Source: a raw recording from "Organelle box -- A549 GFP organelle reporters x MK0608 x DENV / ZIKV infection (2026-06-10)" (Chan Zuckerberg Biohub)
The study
Live A549 human lung adenocarcinoma cells, each well with one GFP organelle marker and one mCherry virus reporter, were imaged in 3D every 6 h on a spinning-disk confocal. Wells were uninfected or infected with dengue or Zika virus, with MK-0608 (an inhibitor of viral genome replication) or DMSO, its solvent.

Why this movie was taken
It is one field of well C6, Zika virus with DMSO. It belongs to a collection comparing infection and drug arms; the G3BP1 set also has Zika with MK-0608 and uninfected cells with either treatment. Top left: GFP-G3BP1, a stress granule marker (maximum projection, perhaps not the full cell depth). Top right: label-free phase, one plane. Bottom left: mCherry pAL17, a Zika translocation sensor; from general knowledge, such sensors are ER-anchored and enter the nucleus once cut by viral protease. Bottom right: merge, GFP green, mCherry magenta. Four frames: 0, 6, 12, 18 h after the first, which was a few hours after virus addition (exact delay and dose not given). 0.352 µm per pixel; fixed contrast, gamma 0.7; bright parts may saturate. No bleaching, drift or focus correction. Cells may move, divide or detach unseen between frames.

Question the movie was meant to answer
Do G3BP1 distribution, sensor location and cell appearance change over 18 h, and in which cells?

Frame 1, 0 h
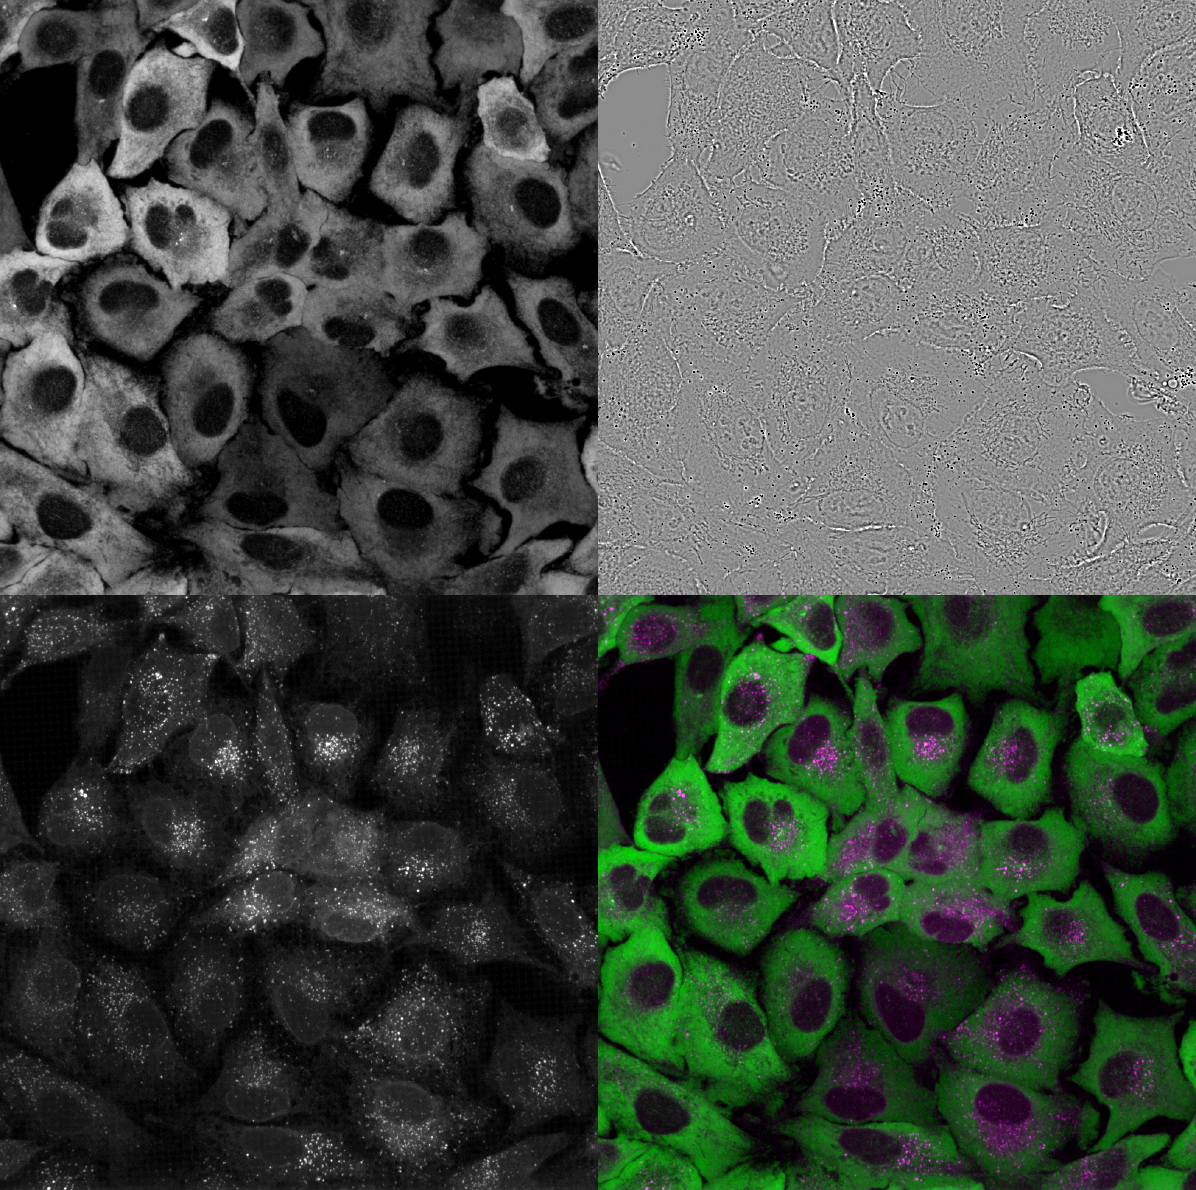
These A549 cells are an epithelial host in which Zika, a positive-strand RNA virus, can replicate unhindered, since DMSO blocks nothing. Zika RNA is translated and copied on ER membranes, and the viral NS2B-NS3 protease cuts the polyprotein there. The pAL17 sensor, if it works as such sensors usually do, sits on the ER until this protease frees mCherry to enter the nucleus. G3BP1 is an RNA-binding protein, normally dispersed in the cytosol. When translation initiation stalls, for example after double-stranded RNA activates PKR, it condenses with untranslated mRNA into stress granules. In other work, Zika often suppresses these granules, so infection need not produce them.

For now, the cells look unstressed and show no clear sign of protease activity. G3BP1 fills the cytoplasm and is excluded from nuclei, at levels that differ between cells. A few have tiny specks beside the nucleus, too small and sparse to call stress granules. The sensor gives a faint cytoplasmic and nuclear-rim signal, consistent with ER, stronger in a central cluster of cells. Its bright juxtanuclear puncta are probably lysosomes holding degradation-resistant mCherry. No nucleus clearly stands out above its cytoplasm. The cells are flat and spread in a nearly continuous layer; several have lobed or multiple nuclei, which infection need not explain. Early infection could still be silent here.

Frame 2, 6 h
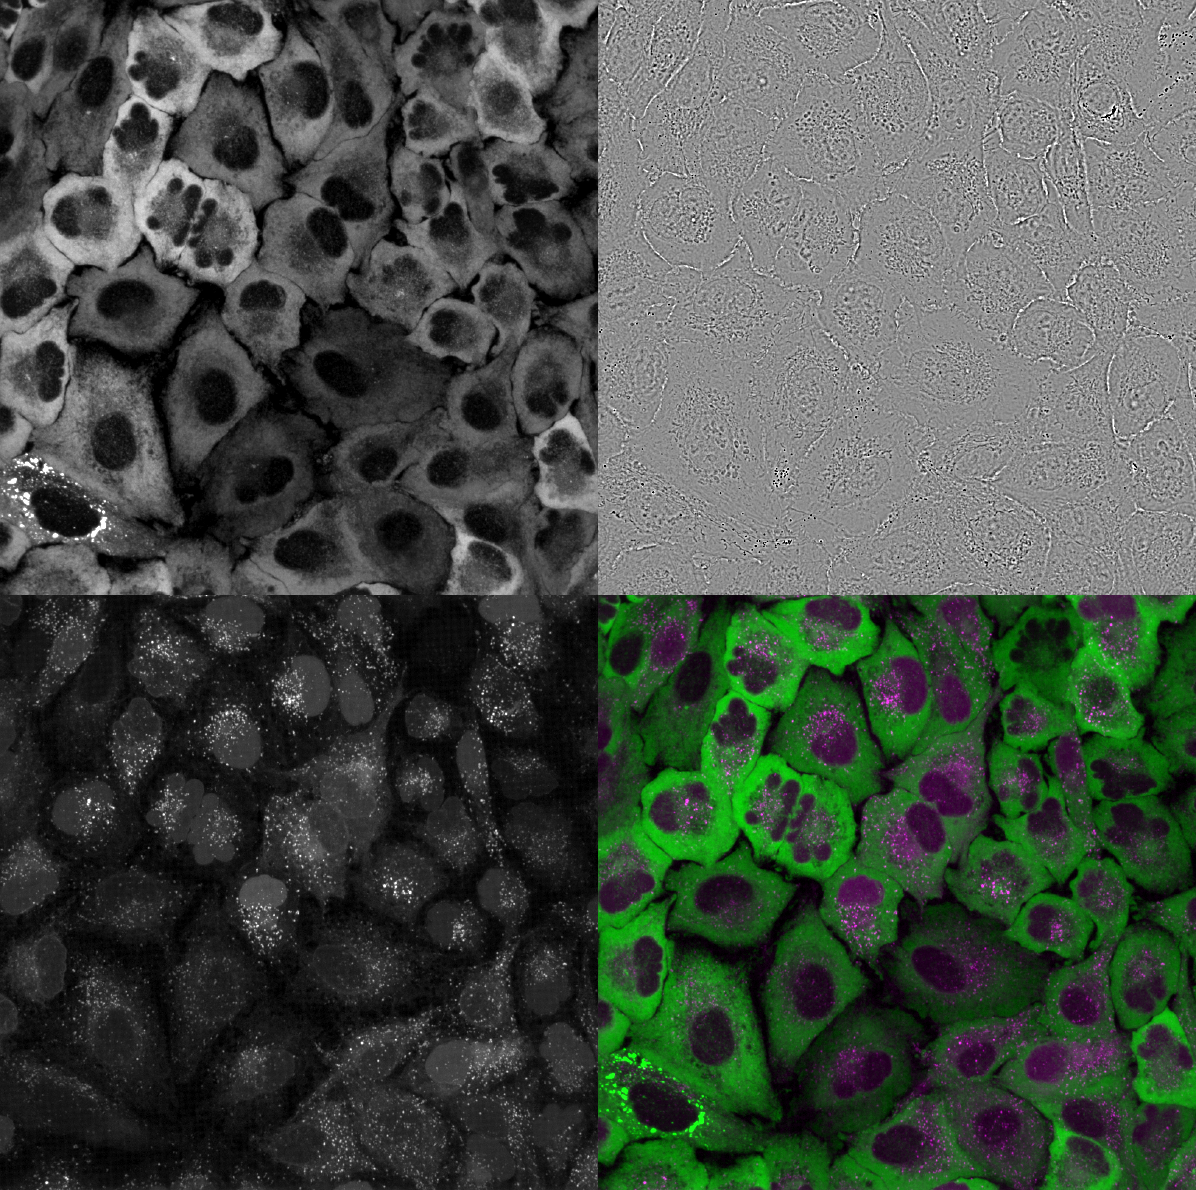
The viral protease now appears active in about half of the cells. Their nuclei fill evenly with mCherry and stand out at least 1.5-fold above the surrounding cytoplasm, while the cytoplasmic signal falls, as expected if NS2B-NS3 is cutting the ER-anchored sensor and so Zika RNA is being translated. The response is patchy: neighbours with dark nuclei may be uninfected, at an earlier stage or poor in sensor.

Lobed and petal-shaped nuclei are more common than before, but they do not mark the infected cells. A strikingly lobed pair is mCherry-positive, yet several other deeply lobed nuclei are dim or dark, and most of the brightest nuclei are smooth. Uninfected A549 cells from this experiment also have lobed nuclei, though deep rosettes look rarer there. Infection may exaggerate a shape these cells already take, for instance as replication membranes gather beside the nucleus, but this frame does not show it.

G3BP1 stays diffuse in nearly all sensor-positive cells, which fits Zika suppressing stress granules but does not prove it; too little viral RNA so far would look the same. One cell at the edge of the field has condensed much of its G3BP1 into large, coarse perinuclear granules, yet its nucleus shows no mCherry rise. It could be infected with little protease activity or stressed for another reason.

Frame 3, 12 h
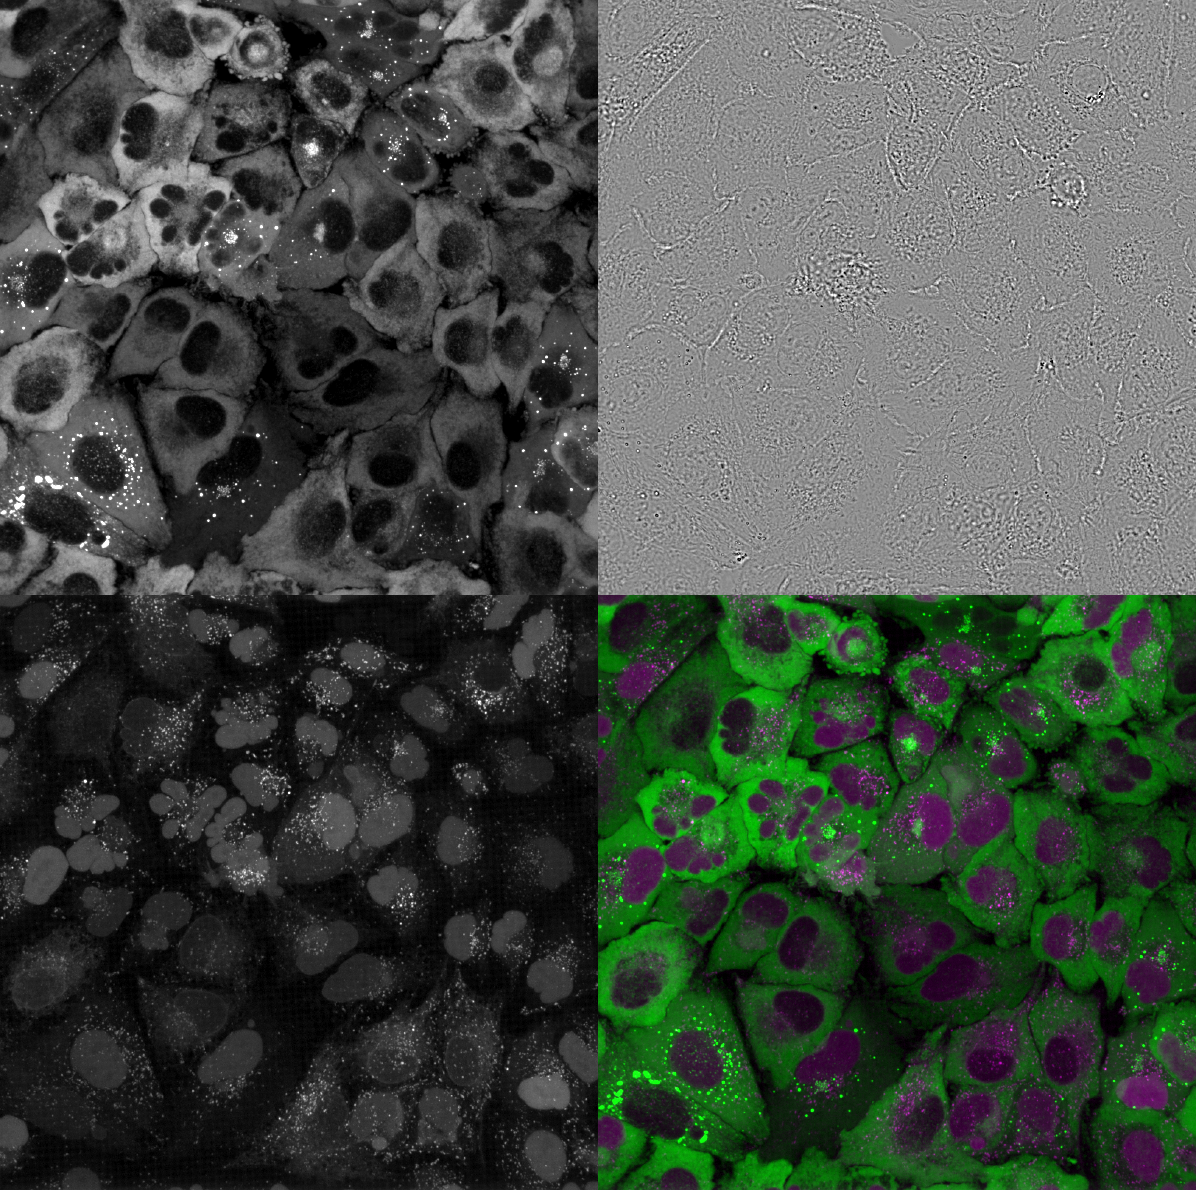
Infection has advanced, and a G3BP1 response and the first cell damage now appear alongside it. Roughly 70-80% of nuclei carry mCherry clearly above their cytoplasm, so viral protease is probably active in most cells.

About fifteen cells now gather G3BP1 into bright foci, and most of them have sensor-positive nuclei. The large cell beside the early granule-bearing cell shows both changes: its G3BP1 was diffuse at 6 h, but granules now ring its mCherry-filled nucleus. This weakens my earlier suggestion that Zika suppresses granules here. Most foci are round and about 1 µm across, unlike the edge cell's coarse clumps. Viral double-stranded RNA could activate PKR and build stress granules, as could ER stress acting through PERK. But in A549 cells double-stranded RNA usually activates RNase L, which blocks true stress granules and makes small round G3BP1 bodies without needing PKR (PMC7008361). G3BP1 alone cannot separate these. Many positive cells still have diffuse G3BP1.

In several cells G3BP1 also clusters tightly beside or within a nuclear indentation. Replication membranes may lie there, but they are unlabelled, and in Zika-infected A549 cells lacking RNase L G3BP1 was not enriched in them (PMC10830107). One sensor-positive cell with G3BP1 foci is small and round, and it and another body look rough in phase, so some cells are probably already failing. The original edge cell keeps its coarse granules; its nucleus is now slightly above its cytoplasm but dimmer than most, so weak infection is possible.

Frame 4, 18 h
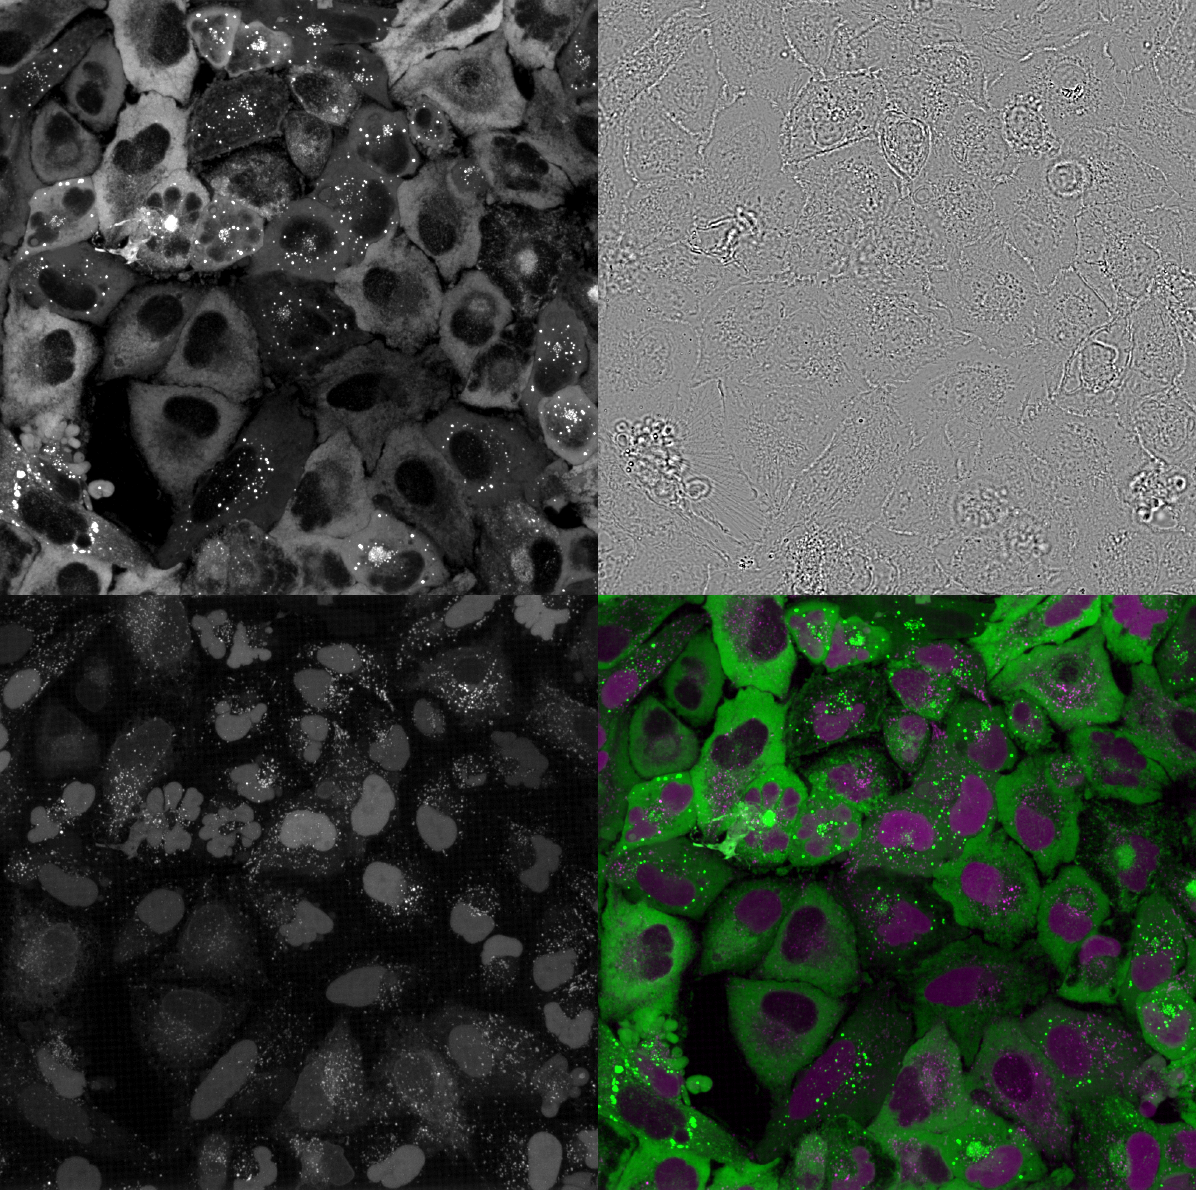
The G3BP1 response has spread, and several cells, at least one of them clearly infected and granule-bearing, now seem to be dying. The number of cells with G3BP1 foci rises from about sixteen to about twenty-four, mostly with mCherry-filled nuclei. Of two adjoining sensor-positive cells near the centre, one had a tight cluster with a few scattered foci and the other diffuse G3BP1; both now hold many scattered foci. Spread across more infected cells, this fits accumulating viral RNA setting off a host RNA sensor, but whether PKR, RNase L or an ER stress kinase acts is not reported here.

The large sensor-positive cell that ringed its nucleus with granules at 12 h has collapsed: bare substrate replaces much of it, beside blebs containing G3BP1, a shrunken mCherry-filled nucleus and retraction fibres in phase. That suggests apoptosis, but other death pathways are possible. Another sensor-positive cell has shrunk around its granules, and a blebbing body at the opposite edge holds a fragmented-looking mCherry nucleus. The collapsed cell's coarse-granule neighbour survives, so granules alone do not set the timing. That neighbour's nucleus, though dim, now stands clearly above its cytoplasm, so it is probably infected too.

Granules may also be reversible: a tapered cell, still sensor-positive, has lost its bright cluster. Cells with dark nuclei, such as the triangular one beside the gap, keep diffuse G3BP1, linking granules to infection without proving cause.

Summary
Zika RNA is translated on the host's ER, where the viral protease probably cuts the pAL17 sensor and frees mCherry to enter the nucleus. The host can respond by condensing G3BP1, either with untranslated mRNA in stress granules or, when RNase L is active, in smaller round bodies. At 0 h, G3BP1 was diffuse, and the sensor looked ER-like with bright puncta that were probably lysosomal. By 6 h, about half of the nuclei had filled with mCherry and one edge cell carried large G3BP1 granules. By 12 h, most nuclei were sensor-positive, about sixteen cells had G3BP1 foci, and the first small, rough cells had appeared. By 18 h, about twenty-four cells had foci, one infected granular cell had collapsed into blebs, and other cells were shrunken or blebbing. Sensor activation therefore generally preceded granules by hours, as expected if viral RNA must accumulate before a host sensor responds. In A549 cells that response is often RNase L bodies rather than PKR-driven stress granules (PMC7008361, PMC11234502), and G3BP1 alone cannot tell them apart. The response was uneven: some infected cells kept diffuse G3BP1, and one seemed to lose its granules. My early view that Zika suppresses granules holds, at most, for some cells.

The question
Yes for the changes, partly for their cause. Sensor location changes clearly: the median nucleus-to-cytoplasm ratio of mCherry rises from about 1.1 at 0 h to 1.5, 2.8 and 3.1. G3BP1 changes in a subset, mainly at 12 and 18 h and mostly in sensor-positive cells; dark-nucleus cells, such as the triangular one, stay diffuse. The edge cell at 6 h is an exception. Rough or shrunken cells appear at 12 h, and blebbing and detachment are clearest at 18 h. In two uninfected fields the ratio stayed near 1 and G3BP1 foci did not increase, so both changes go with infection. In one Zika field with MK-0608 the sensor moved later (ratio 1.3 at 12 h, 2.1 at 18 h) and only a few cells made granules, so the drug seems to delay rather than abolish them. These are single wells, and six-hour gaps make identities, granule lifetimes and death sequence uncertain.

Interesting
Many nuclei become petal-like around a central cytoplasmic area, most strikingly at 6 to 18 h. Replication membranes, which gather at the microtubule-organizing centre inside a vimentin cage in Zika-infected A549 cells (PMC13288479), could indent them. I am confident of the shape, less so of the cause: lobing existed at 0 h and in uninfected wells, and at 6 h several deeply lobed nuclei lacked mCherry. Staining double-stranded RNA, lamin, vimentin and tubulin, with and without infection, would test this.

G3BP1 sometimes forms a compact cluster in the nuclear hollow, unlike scattered granules, at 12 and 18 h. It could be granules gathered at the organizing centre, or simply thicker cytoplasm in projection. Recruitment to viral RNA is less likely, since G3BP1 was not enriched at Zika replication organelles in A549 cells lacking RNase L (PMC10830107). Confidence is low to moderate. Optical sections with viral RNA FISH, NS3 and eIF3 staining would separate these.

The edge cell made coarse granules by 6 h without nuclear mCherry, became dimly sensor-positive by 18 h, and outlasted its infected neighbour. Its coarse clumps look like true stress granules, while the small round foci elsewhere look more like RNase L bodies. It may express little sensor, be infected but slowed, or lack RNase L activity. Its granules and survival are clear; the cause is not. Phospho-eIF2α and TIA1 staining, RNase L and PKR knockouts and 15-minute imaging with a caspase reporter would help.

